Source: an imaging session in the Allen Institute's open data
# A rarely active go cell and two slow brakes: motor cortex in a brain–computer interface that the mouse did not master

This mouse earned water on 62 of 63 consecutive trials by moving a spout with signals from her motor cortex. It looks like skill, but the one neuron that pushed the spout forward gave less than one visible event a minute. The spout crept in mainly on measurement noise. Two other neurons could hold it back, and they switched on and off together in bouts lasting tens of seconds, as they had done before the task began.

That accident makes the session useful. Because the spout moved at largely random moments, its steps worked as a probe of the cortex. The large bursts that swept the imaged patch during trials, which could easily be read as commands, mostly came after the spout had moved.

## The circuit and the task

Excitatory neurons in layer 2/3 of motor cortex receive input from sensory cortex and thalamus, excite one another, and feed the deeper neurons that drive movement. A brain–computer interface connects a few of them directly to an outcome. In the published version of this task, one chosen neuron moves a water spout, and mice roughly double its activity within 40 trials (Daie and colleagues, 2026, preprint).

Here a ten-month-old female mouse sat head-fixed in a tube. Her excitatory neurons carried the calcium indicator jGCaMP8s, which brightens when a cell fires. A patch of primary motor cortex 0.6 mm wide, 125 µm below the surface, was imaged 19 times a second. Of 239 outlined cells, 226 were distinct and stayed in view. Their average brightness is called "the field" below. It includes light from the surrounding axons and dendrites, so it reflects input as well as local firing. Sizes are percentages of baseline brightness, and ± marks a standard error.

After six minutes of rest and 22 warm-up trials came the main run of 152 trials in 24 minutes. On each trial the spout withdrew and a tone sounded. Neural signals then had ten seconds to bring the spout back, in about eleven half-millimetre steps, and a lick released water. Running, pupil size and body movement were not available. Small shifts of the brain are the only sign of movement other than licking.

## Three cells moved the spout, and success followed the threshold

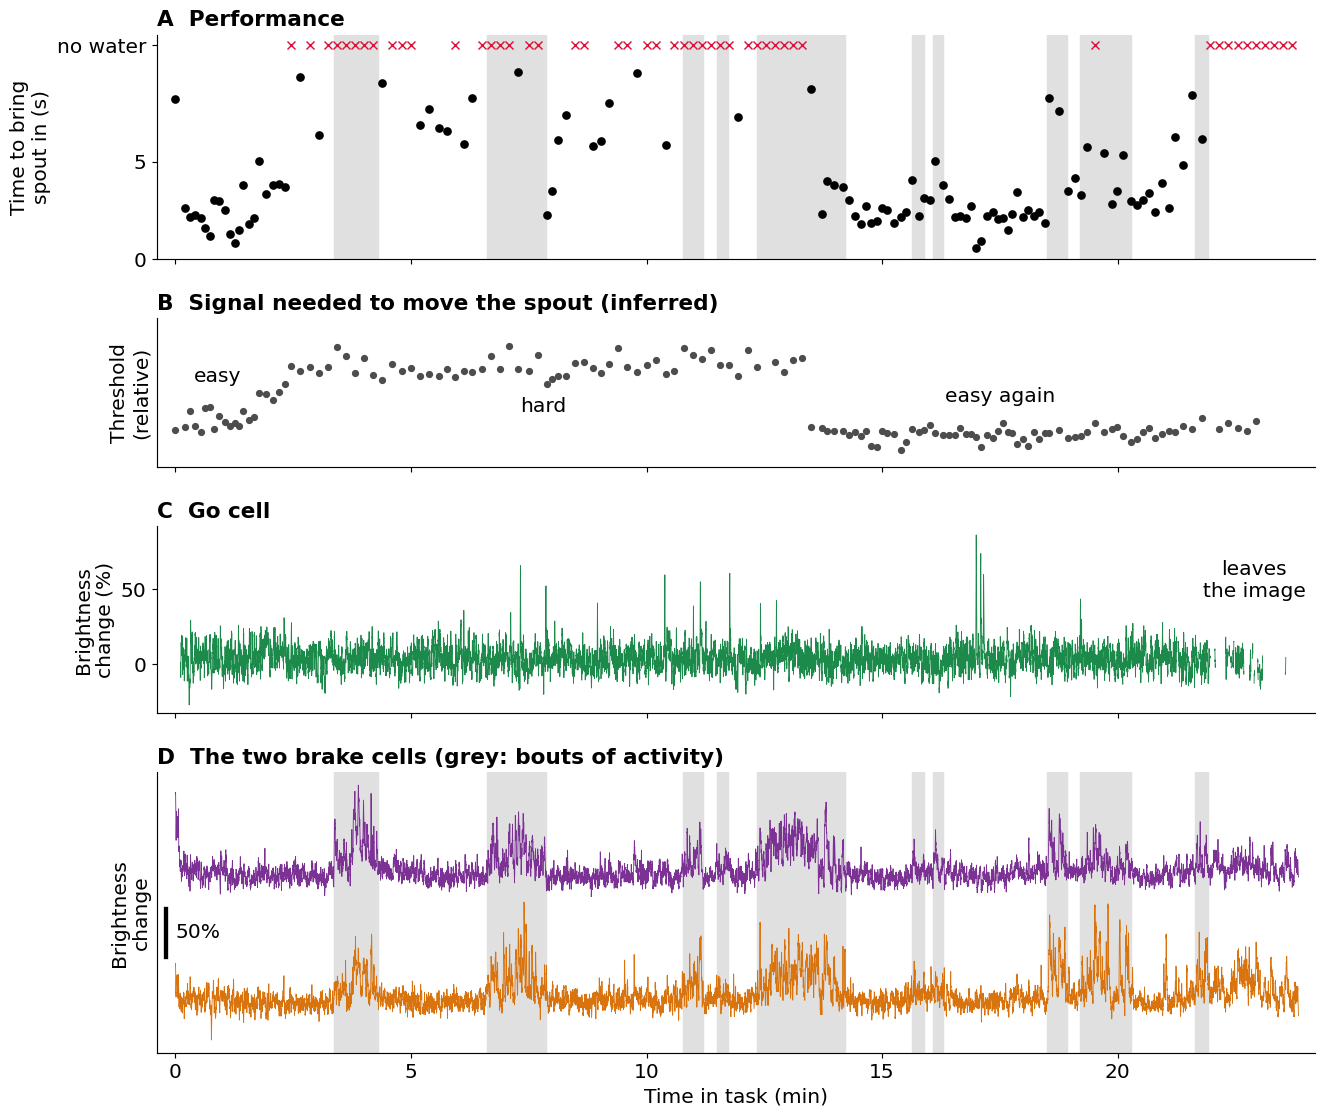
The saved settings list every outlined cell, but only three had a detectable hold on the spout. When one of them brightened, the spout stepped forward about 0.35 s later. Call it the go cell. When either of two others brightened, steps became less likely, with about a half and a third of the go cell's weight. Call them the brake cells. These names describe their role in the apparatus; all three are presumably excitatory neurons. The rule is inferred from the spout's behaviour, and it also held in the warm-up trials.

Performance went through four phases (panel A). The first 16 trials were all rewarded, with the spout arriving in a median of 2.1 s. Over the next six trials the signal needed to move it rose in two stages (panel B), and only 20 of the 58 trials in the resulting hard phase were rewarded. On trial 80 the threshold abruptly fell, and the run of 62 rewards in 63 trials followed. The spout now moved four times as fast, although the three cells' combined signal was on average less favourable than before. Most likely the experimenter adjusted the difficulty, though no record says so.

The last ten trials all failed. The go cell lay at the very edge of the image, and slow drift of the brain put it out of view for 71% of that time. Both brake cells had also grown over a quarter brighter.

The hard phase was the mouse's chance to learn, and there is no sign that she did. She earned 11 rewards in its first 29 trials and 9 in its second 29. The go cell brightened by 2% between the halves, a change that nearly a fifth of the other cells matched or exceeded.

## The go cell's noise outweighed its firing

The go cell produced only 16 clear calcium transients in 22 minutes (panel C). That was more than nearly nine in ten of the other cells showed, but far too few to run the task. The events were effective: one preceded the fastest trial of the run, which took 0.6 s. Yet they accompanied only 5% of the spout's steps and 3 of the 103 rewards.

The rest of its signal was mostly flicker that barely carried over from one image to the next (correlation 0.11, typical of this noisy recording), whereas a real calcium transient spans many images. In the hard phase, nearly nine in ten of the combined signal's threshold crossings lasted a single image. The go cell's flicker alone would have kept that signal above threshold about three quarters as long, and its slower changes alone, transients included, only about a seventh as long. Single spikes too small to detect may have contributed, but noise did most of the work.

This may explain the lack of learning. Reward can strengthen a pattern of activity only if that pattern tends to come before reward, and here about 97% of rewards arrived without a visible event in the go cell. Daie and colleagues chose active neurons for a related reason: a silent cell gives the animal no feedback to learn from. Eleven minutes of hard trials may also simply have been too short.

## The brake cells share a slow switch

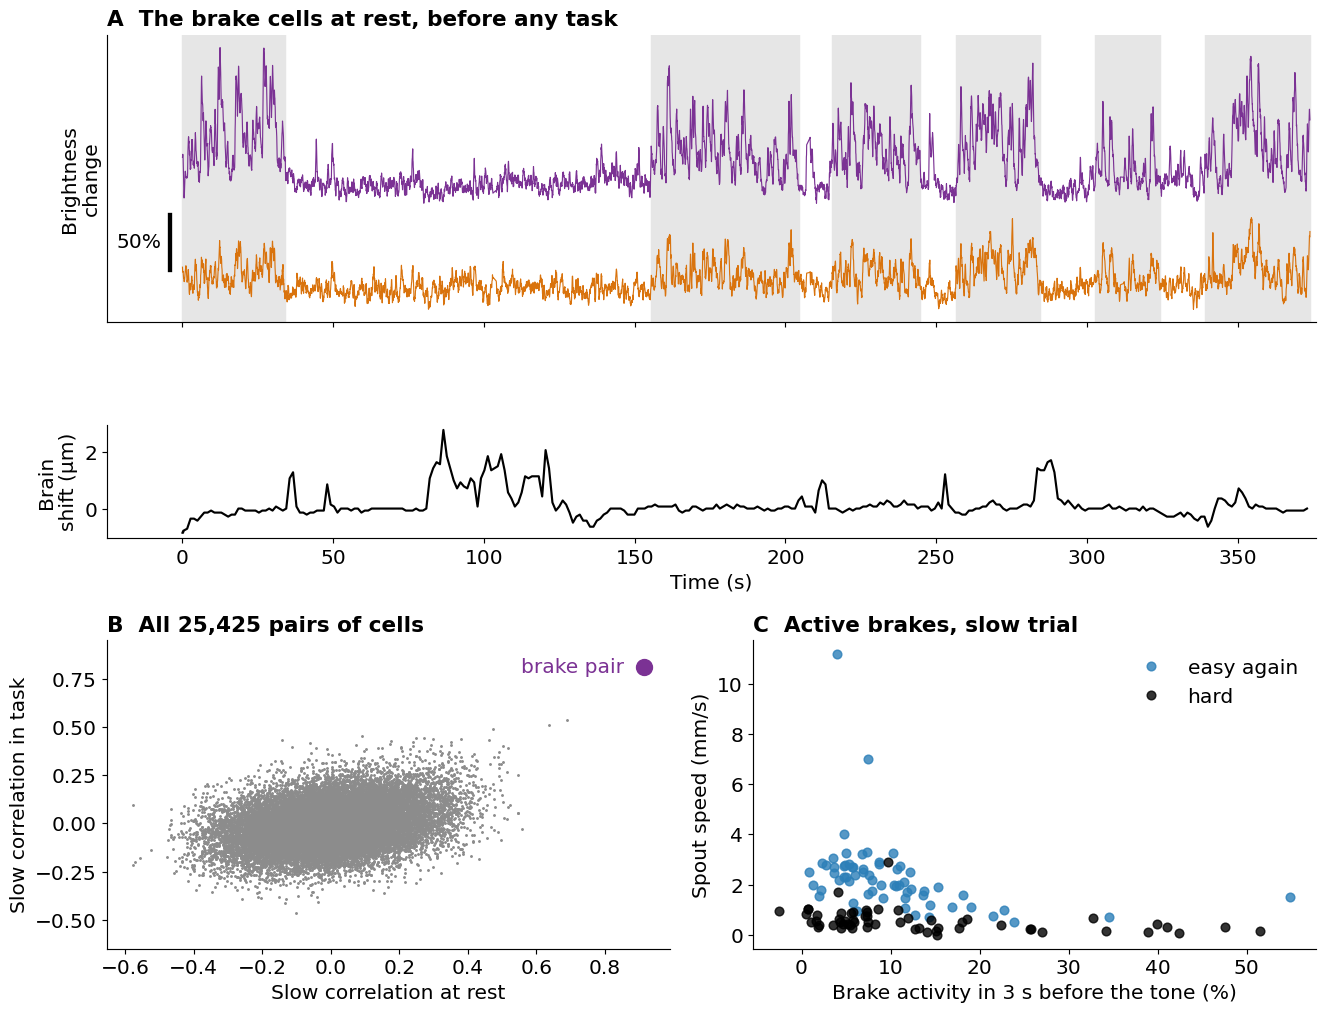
The two brake cells had the most distinctive activity in the field. At rest, with no tone, spout movement or water, they alternated between quiet stretches and bouts of dense transients (panel A). Six bouts, with a median length of 32 s, filled 53% of the rest period. In the task they stayed quiet for most of the first three minutes. Then the bouts returned, ten in all, lasting 13 to 112 s and filling 32% of the time.

No other cells were so tightly linked (panel B). Over five-second stretches, with the field's common signal set aside, their correlation was 0.92 at rest and 0.81 in the task. That was the highest of all 25,425 pairs in both conditions, and the typical pair was near zero. The link therefore existed before the day's first reward.

Could they be one neuron seen twice? Their image noise was nearly independent, so the outlines hardly overlap, if at all. In the task, 43% of the second cell's transients had no counterpart in the first. At rest, however, the second usually echoed the first at less than half the size. There are at least two sources, but some light may spill from one into the other and inflate their correlation.

It is probably no coincidence that this pair controlled the spout. The go cell was out of view for 84% of rest and slid in when the brain shifted, mostly while the pair was quiet. If its absences count as darkness, these three cells lead the strongest pattern of fluctuation at rest, with the same signs as in the rule. A fair guess is that the rule was fitted to resting activity, and that the go cell owed its role to its disappearances.

Because of the rule, the bouts were costly. In the hard phase, 1 of the 20 trials that fell within its five bouts was rewarded, against 19 of 38 outside. In the later easy phase, bouts lengthened the spout's journey from 2.4 to 4.1 s. The pair's activity in the three seconds before the tone already predicted a slow trial (panel C; rank correlations with spout speed of −0.54 and −0.60 in the two phases). That the brakes slow the spout is built into the apparatus. The biological result is that their state persisted across trials, and that it kept returning even though it cost water.

## The switch looks like a state of stillness

The bouts were faintly present in the wider circuit. The pattern across the other cells predicted the pair's activity in held-out stretches of the session with a correlation of about 0.6. After allowing for brain position, licking and spout steps, the prediction still beat anything obtained with mismatched times.

The pair was most active when the mouse seemed still. In hard trials, away from licking, the brain moved about a third less during bouts than between them. At rest, the pair averaged 19% above baseline while the brain lay still and sat at baseline while it was clearly displaced, though it could fall quiet seconds before a twitch. In the hard phase the brain also lay about 1.5 µm to one side during bouts, which raises the worry that the cells just slid in and out of focus. But at rest both states occurred at the same position, and the bouts consisted of separate fast transients.

Other work offers a mechanism. About half of the layer 2/3 neurons in whisker motor cortex fire less when whisking begins (Sreenivasan and colleagues, 2016). In deeper motor cortex, some neurons are suppressed during movement because the large voltage swings of quiet wakefulness disappear (Schiemann and colleagues, 2015). The brake cells may likewise be driven by input that is strongest when the animal settles. This is a guess, and a particular posture would fit as well.

The bouts were not simply the mouse giving up. One began amid an unbroken run of rewards, and another continued through six rewards. When water arrived during a bout, she licked about as promptly and as much as usual.

## Field-wide bursts mostly follow the spout

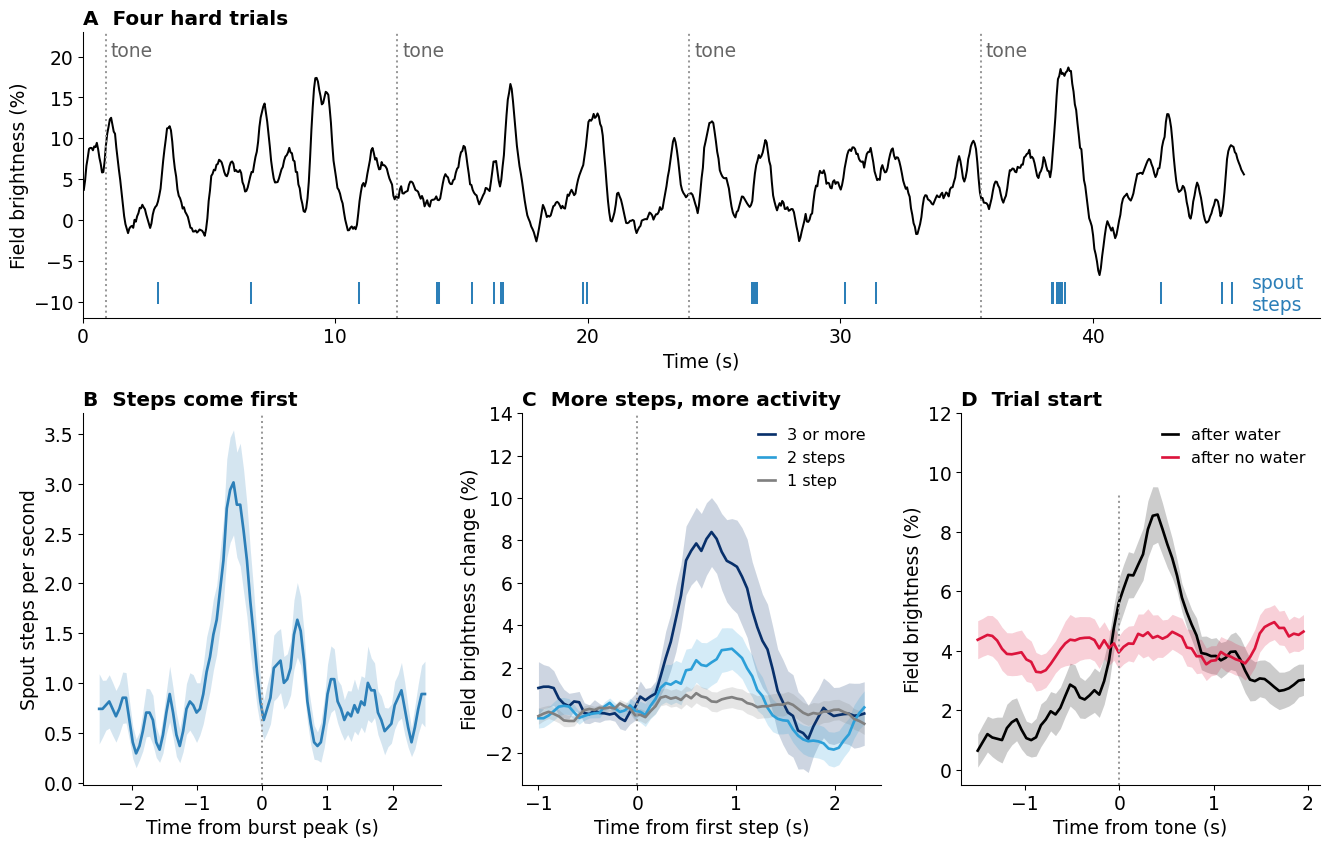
While the mouse waited for the spout in hard trials, the field produced bursts of about 10% lasting about a second (panel A). They came 8.6 times a minute, against 1.4 at rest, and 194 of the 226 cells brightened with them. Smaller swells were common even at rest, and in the task they were less closely tied to the spout.

The bursts look like attempts to move the spout, but the order is wrong. Stepping peaked about 0.45 s before the top of a burst (panel B). A step had occurred in the preceding second for 76% of bursts, compared with 44% of arbitrary moments. The field was flat before a group of steps and began rising about 0.2 s after the first. The rise grew with the number of steps in half a second: 0.6 ± 0.4% for one, 2.0 ± 0.9% for two and 6.7 ± 1.6% for three or more, the last from only 11 cases (panel C).

After allowing for the preceding activity of the field and of the three controlling cells, each step added 1.2% on average. The effect appeared in both halves of the hard phase and exceeded all of 1,000 comparisons with mismatched times. Individually, 139 cells brightened reliably and one dimmed. A clock error cannot account for the order, because each step also left a brief mechanical dip in the image within one frame of its recorded time.

Two results limit the claim. About a quarter of bursts had no step just before them. And isolated steps were not clearly more effective than near misses, when the three cells almost triggered a step. The evidence is strongest for several steps in quick succession.

The probable route is sensory. In the published apparatus the mouse feels the spout's approach with her whiskers, and whisker sensory cortex strongly drives the motor cortex it projects to (Sreenivasan and colleagues, 2016). She may equally have felt the jolt of each step or heard the motor. The brain also shifted more around bursts, so the activity may reflect her reaction to the spout as much as the sensation itself.

This feedback reached one of the controlling cells. The go cell did not respond to steps, while the second brake cell gained 3.0% per step, one of the largest responses in the field. Its weight in the rule was small, however, and one advance of the spout did not measurably hinder the next.

## The start of a trial registers mainly after water

The same tone opened every trial, but the field's response depended on what had just happened (panel D). In the hard phase, it rose by 5.0 ± 0.8% when the previous trial had been rewarded and by 0.3 ± 0.7% when it had not. The difference remained on trials with no early spout step. Nor was it just recovery from the dimming that follows water, because the field overshot the level seen after failures by three percentage points.

The rise began slightly before the tone, as the spout pulled away from the mouth. These cells, taken together, therefore seem to care little about the tone. The likelier trigger is the loss of a spout that was within reach, or the movement the mouse makes in response. Failed trials on which the spout had come more than halfway were followed by only a small, uncertain rise (1.2 ± 1.1%). Reward and spout position always went together, so a memory of the outcome cannot be separated from a response to touch.

## Drinking dims the field, with one striking exception

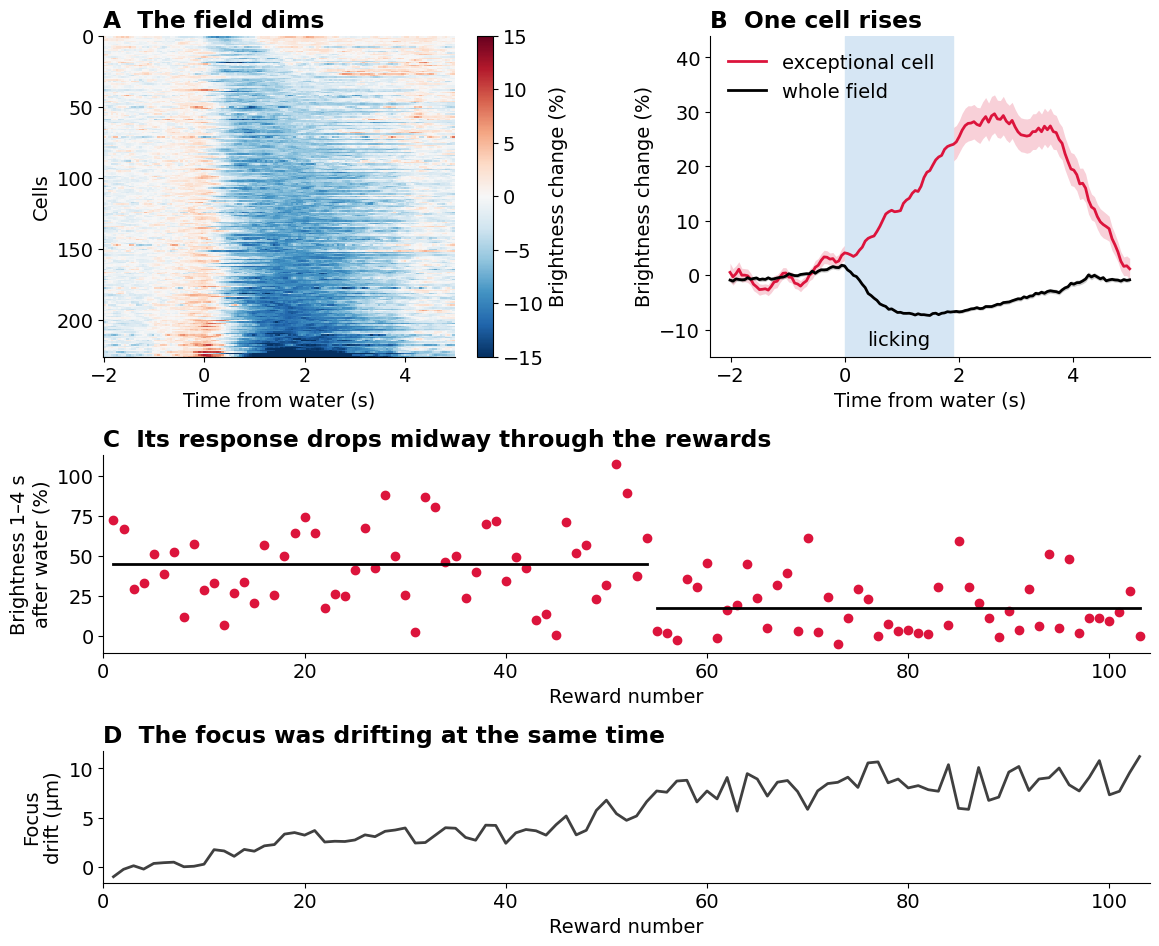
Water produced the most dependable event of the session. The field dimmed after every one of the 103 rewards, by 6.8% on average, and 200 of the 226 cells dimmed reliably (panel A). The drop was half complete in 0.5 s, deepest at 1.5 s and half recovered by 3.3 s, outlasting a licking bout of about 1.9 s. The field fell 4.6 percentage points below its usual waiting level, so this was more than the end of the response to the spout.

A plausible reading is that this patch is engaged by the approach of the spout and loses its drive once the mouse settles to drink. The brain shifted during licking, but the drop was nearly as large on the third of rewards with the least displacement (6.4%) as on the third with the most (7.4%). Part of it may still be optical. Changes in blood vessels can alter two-photon signals by amounts comparable to neural responses (Yogesh and colleagues, 2025), and nothing here measures them.

Only two cells brightened reliably, one of them by just 3%. The other rose by 29%, peaking 2.6 s after water and staying high after the licking had stopped (panel B). It did not respond when a trial ended without water. Its slow build-up fits the aftermath of reward, perhaps swallowing, better than it fits individual licks.

This cell's response held near 45% above baseline for the first 54 rewards and then dropped to 17% (panel C), while the field's dimming held steady. Waning thirst is a tempting explanation, since licks per reward fell from 20 in the opening trials to 11 in the closing ones. But licking stayed at about 16 per reward across the drop, whereas the focus moved by about 4 µm just then (panel D). The cell may simply have slipped partly out of the imaged plane.

## Most cells show one shared signal

Only 52 of the 226 cells, or 23%, produced at least three large transients of their own during the task, and 75 produced none. The recording could detect only events above roughly 30%, so those cells were not necessarily silent. Even so, just 11 cells showed no reliable change with bursts, trial starts or water.

Nearly everything responded, then, while few cells showed large events of their own, and the responses shared one pattern. Cells that brightened most in bursts also brightened most at trial start (correlation across cells 0.75) and dimmed most after water (−0.80). The nine bursts at rest resembled the task bursts more loosely (0.45). The simplest explanation is a common signal in the surrounding mesh of axons and dendrites, which each outline picks up to a different degree. The counts of responsive cells above describe how widely that signal spreads, and probably overstate how many neurons fire.

In this one mouse on one day, this patch of motor cortex showed activity on two levels. A broad, fast signal followed the spout's movements and subsided during drinking. Within it, a few neurons kept much slower schedules: one for the seconds after water, and a pair for a state lasting tens of seconds. The interface depended on that pair, so at any given difficulty the mouse's fortunes rose and fell with a state she showed no sign of controlling.

